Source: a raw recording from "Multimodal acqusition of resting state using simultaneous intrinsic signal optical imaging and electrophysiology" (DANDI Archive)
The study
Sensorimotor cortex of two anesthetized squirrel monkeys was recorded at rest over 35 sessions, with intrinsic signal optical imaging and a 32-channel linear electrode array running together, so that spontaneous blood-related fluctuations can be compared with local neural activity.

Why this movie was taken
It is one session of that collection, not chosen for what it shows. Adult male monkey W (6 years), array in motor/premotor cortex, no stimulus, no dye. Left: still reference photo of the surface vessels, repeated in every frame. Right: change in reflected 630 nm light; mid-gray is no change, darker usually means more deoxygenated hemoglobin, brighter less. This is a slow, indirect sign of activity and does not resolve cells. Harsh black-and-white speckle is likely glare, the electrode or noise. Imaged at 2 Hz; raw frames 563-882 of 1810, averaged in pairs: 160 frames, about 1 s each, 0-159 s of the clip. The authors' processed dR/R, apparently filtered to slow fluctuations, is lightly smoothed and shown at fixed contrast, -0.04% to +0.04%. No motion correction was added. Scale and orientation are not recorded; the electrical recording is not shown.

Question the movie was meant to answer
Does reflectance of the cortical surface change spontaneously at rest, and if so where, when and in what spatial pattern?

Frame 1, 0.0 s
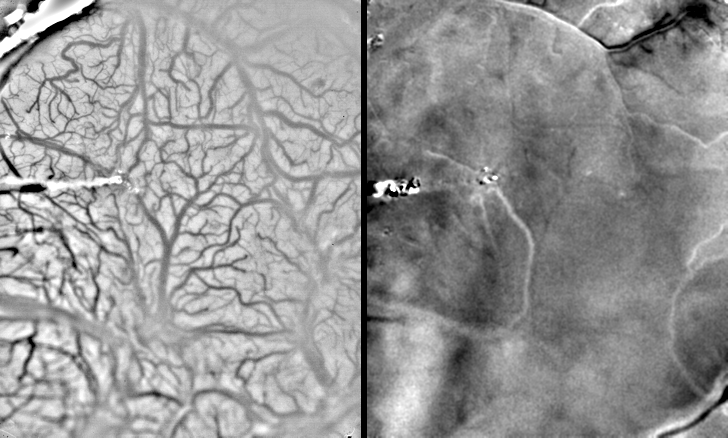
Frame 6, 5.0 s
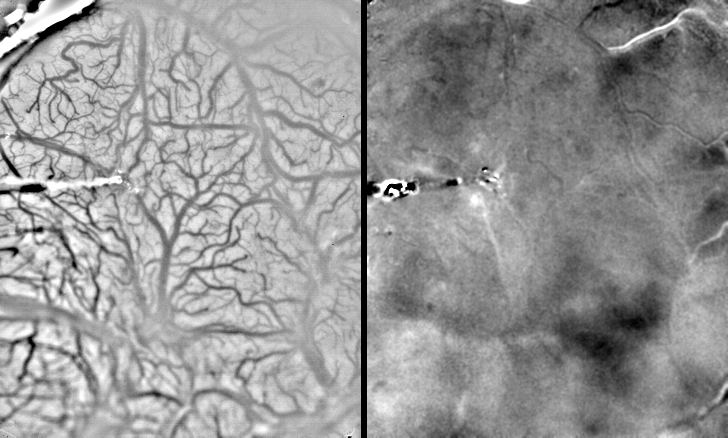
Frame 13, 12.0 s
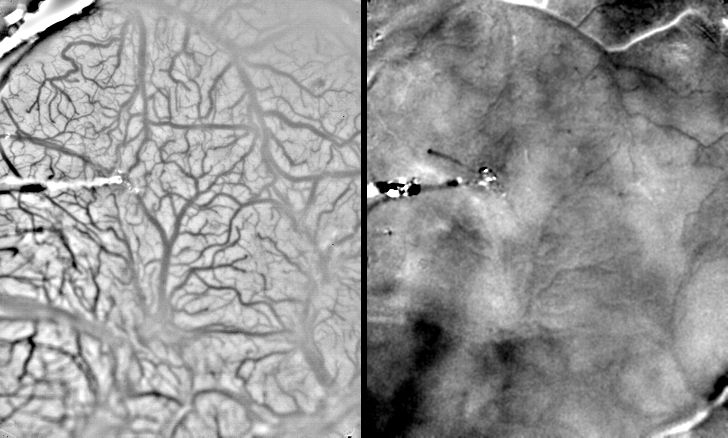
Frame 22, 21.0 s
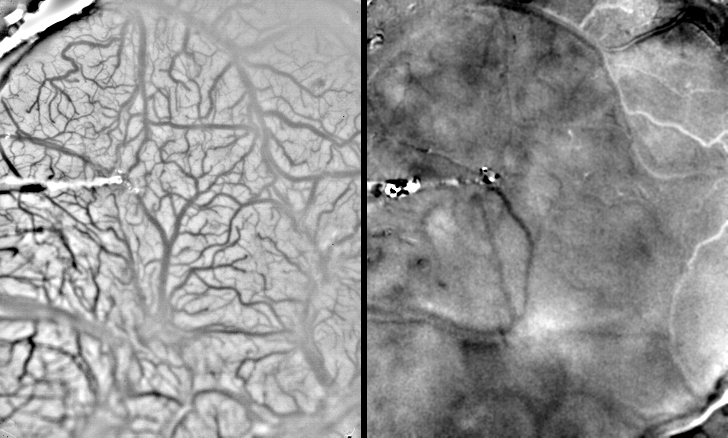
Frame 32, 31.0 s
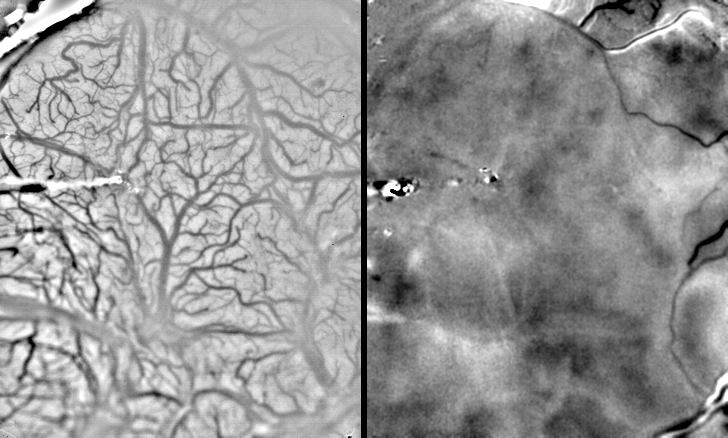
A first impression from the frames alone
Two distant cortical territories repeatedly go dark at about the same times. In the sampled frames the wedge beside the trunk and the far-edge oval are both darker around 0, 40-45, 115-118 and 149-155 s, and both brighter around 21 and 99-104 s, while much of the cortex between them does not follow. The notes treat each territory as being on its own schedule and never compare them. Shared timing between separated territories could reflect distributed resting activity, a common arterial supply or common vasomotion. Subtracting a field average readily creates false opposite signs but less readily creates selective co-darkening of two patches. The match is imperfect: the oval is bright at 62 s while the wedge is near neutral, the wedge darkens near 77-81 s before the oval does near 84-86 s, and at 140 s the oval is bright while the wedge is slightly dark. With so few slow cycles, chance agreement is a real possibility.

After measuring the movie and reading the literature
Two cortical patches darken together, one session only
In one 160-second excerpt from a resting, anesthetized monkey, two separate patches of cortex darken and brighten roughly together, but the same two patches show no such link in excerpts from three other recordings of this animal.

Repetition went against the finding, and its cause could not be tested. The wedge beside the vessel trunk and the oval at the far edge co-fluctuate in 1 of 4 excerpts from this monkey. The other three give -0.40, -0.15 and -0.17 at the same vessel-registered places.

In this excerpt the first reader saw correctly. The mean traces correlate at 0.69, while middle cortex follows neither, and every 80 s window gives 0.58-0.72. But the match is loose. The oval tends to follow by about 3 s, single minima differ by 2-10 s, the listed match at 149 s fails, and shifting the ROIs drops r to as little as 0.21. The oval is also not isolated: it ends a long far-side band, and the wedge has a second focus across the trunk.

Statistically the result is borderline. There are about 13 independent samples. Coupling is 0.90 below 0.03 Hz and -0.63 above 0.06 Hz. In the slow band, unrelated sessions reach 0.89 by accident. The drawn pair gives p = 0.006, but 0.13 if the best left patch may be chosen. Against my reading, left-right coupling as a group exceeds surrogates here (p = 0.042 and 0.013) and in one other session, though not in the remaining two. Some shared drive in some sessions is thus plausible, but this pair does not carry it from session to session.

The same method does find a stable relation. The oval and its neighbouring band correlate in 4 of 4 sessions, 0.49-0.80, although in the slowest band one session gives only 0.08.

Could processing have produced it? Partly. The field mean appears already removed, which reshapes correlations, but conditioning on it leaves 0.71. Filtering to slow changes lengthens autocorrelation and so inflates chance matches. Averaging in pairs and light smoothing are too fine to link distant patches (inference). Excerpting could: 320 of 1810 raw frames are shown, and brief windows in two other sessions reach 0.75 and 0.67 for this pair. Displacement predicts ROI means over 300 times too small, though regressing it lowers r to 0.51-0.63, and movement across broad illumination gradients is untested.

I favour a session-specific alignment of very slow blood signals (about 55%), with a state-dependent shared drive as the main rival (about 32%). A stable network or fixed shared artery between these two places is unlikely. The record reports nothing of this kind, and no source paper was found. The nearest paper opened, PMC8920489, already describes false correlations from autocorrelated resting optical signals.

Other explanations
1. State-dependent shared drive (slow vascular wave, blood-pressure, CO2 or anesthesia swing acting on several regions), about 32%. For: 3-5 s lag, slow-band coupling, group test p = 0.013-0.042. Another session also has strong left-right pairs (maximum 0.78, p < 0.001), though the wedge-oval pair is not among them. Against: two of four sessions show no group excess (p = 0.09 and 0.51); mid-cortex does not follow; no physiological record.
2. Stable functional network joining these two territories, about 5%. For: selective seed map. Against: 0 of 3 repeats. Main-session pairs over 150 px with r >= 0.55 average -0.15, 0.00 and -0.23 elsewhere. General long-range similarity with the main session is weak: 0.23, 0.29, -0.09.
3. Fixed shared artery, about 3%. For: vessels border both patches (inference). Against: same vessels, no link in 3 of 3 sessions.
4. Movement or processing (field-mean removal, slow filter) as the main cause, about 5%. For: displacement correlates with both traces (-0.62, -0.48) and r drops to 0.51-0.63. Against: predicted ROI mean is far too small, partial r given the field mean is 0.71. Caveat: displacement was estimated from a contrast-stretched still picture and fine detail, so movement across broad illumination gradients is untested.

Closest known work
Nearest: PMC8920489 (opened, passages). Mouse resting optical intrinsic signal: temporal autocorrelation leaves few effective degrees of freedom, and traces from different runs give many false significant correlations. Same problem and the same cross-run null; differs in species and in scoring whole maps. Left as new: only one more instance, in squirrel monkey, of a pair that is strong in one excerpt and absent in three.
- PMC12715225 (opened, passages): anesthetized rat vasomotion near 0.1 Hz, a slow form travelling along the middle cerebral artery, largely independent of neural activity. Same idea of vascular territories with lags; our coupling is below 0.06 Hz.
- PMC6099526 (opened, passages): human cortex, slow oscillations in localized regions with their own frequency and continuous phase variation. Same local patches; differs in stable rhythms near 0.1 Hz.
- PMC5167001 (opened, passages): anesthetized squirrel monkey S1 fMRI; anesthesia level changes low-frequency power and connectivity. Same species, different area and method.
- PMC10518810 (not opened; abstract opening): whole-brain squirrel monkey resting networks by fMRI.

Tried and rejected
- First registration search gave no output and was redone at reduced size; vessel overlays align well.
- Displacement as the full cause: not supported, but it lowers r and broad-gradient movement is untested.
- Single large event as cause: rejected, r = 0.66 without it.
- ROI misplacement as the reason for non-repetition: rejected by shifting ROIs.
- Too slow or lenient a null: repeated in the slow band and with both sides free; this made pure chance less certain, and its probability was lowered from about 70% to 55%.
- Not possible here: all 1810 raw frames, unfiltered data, array trace.

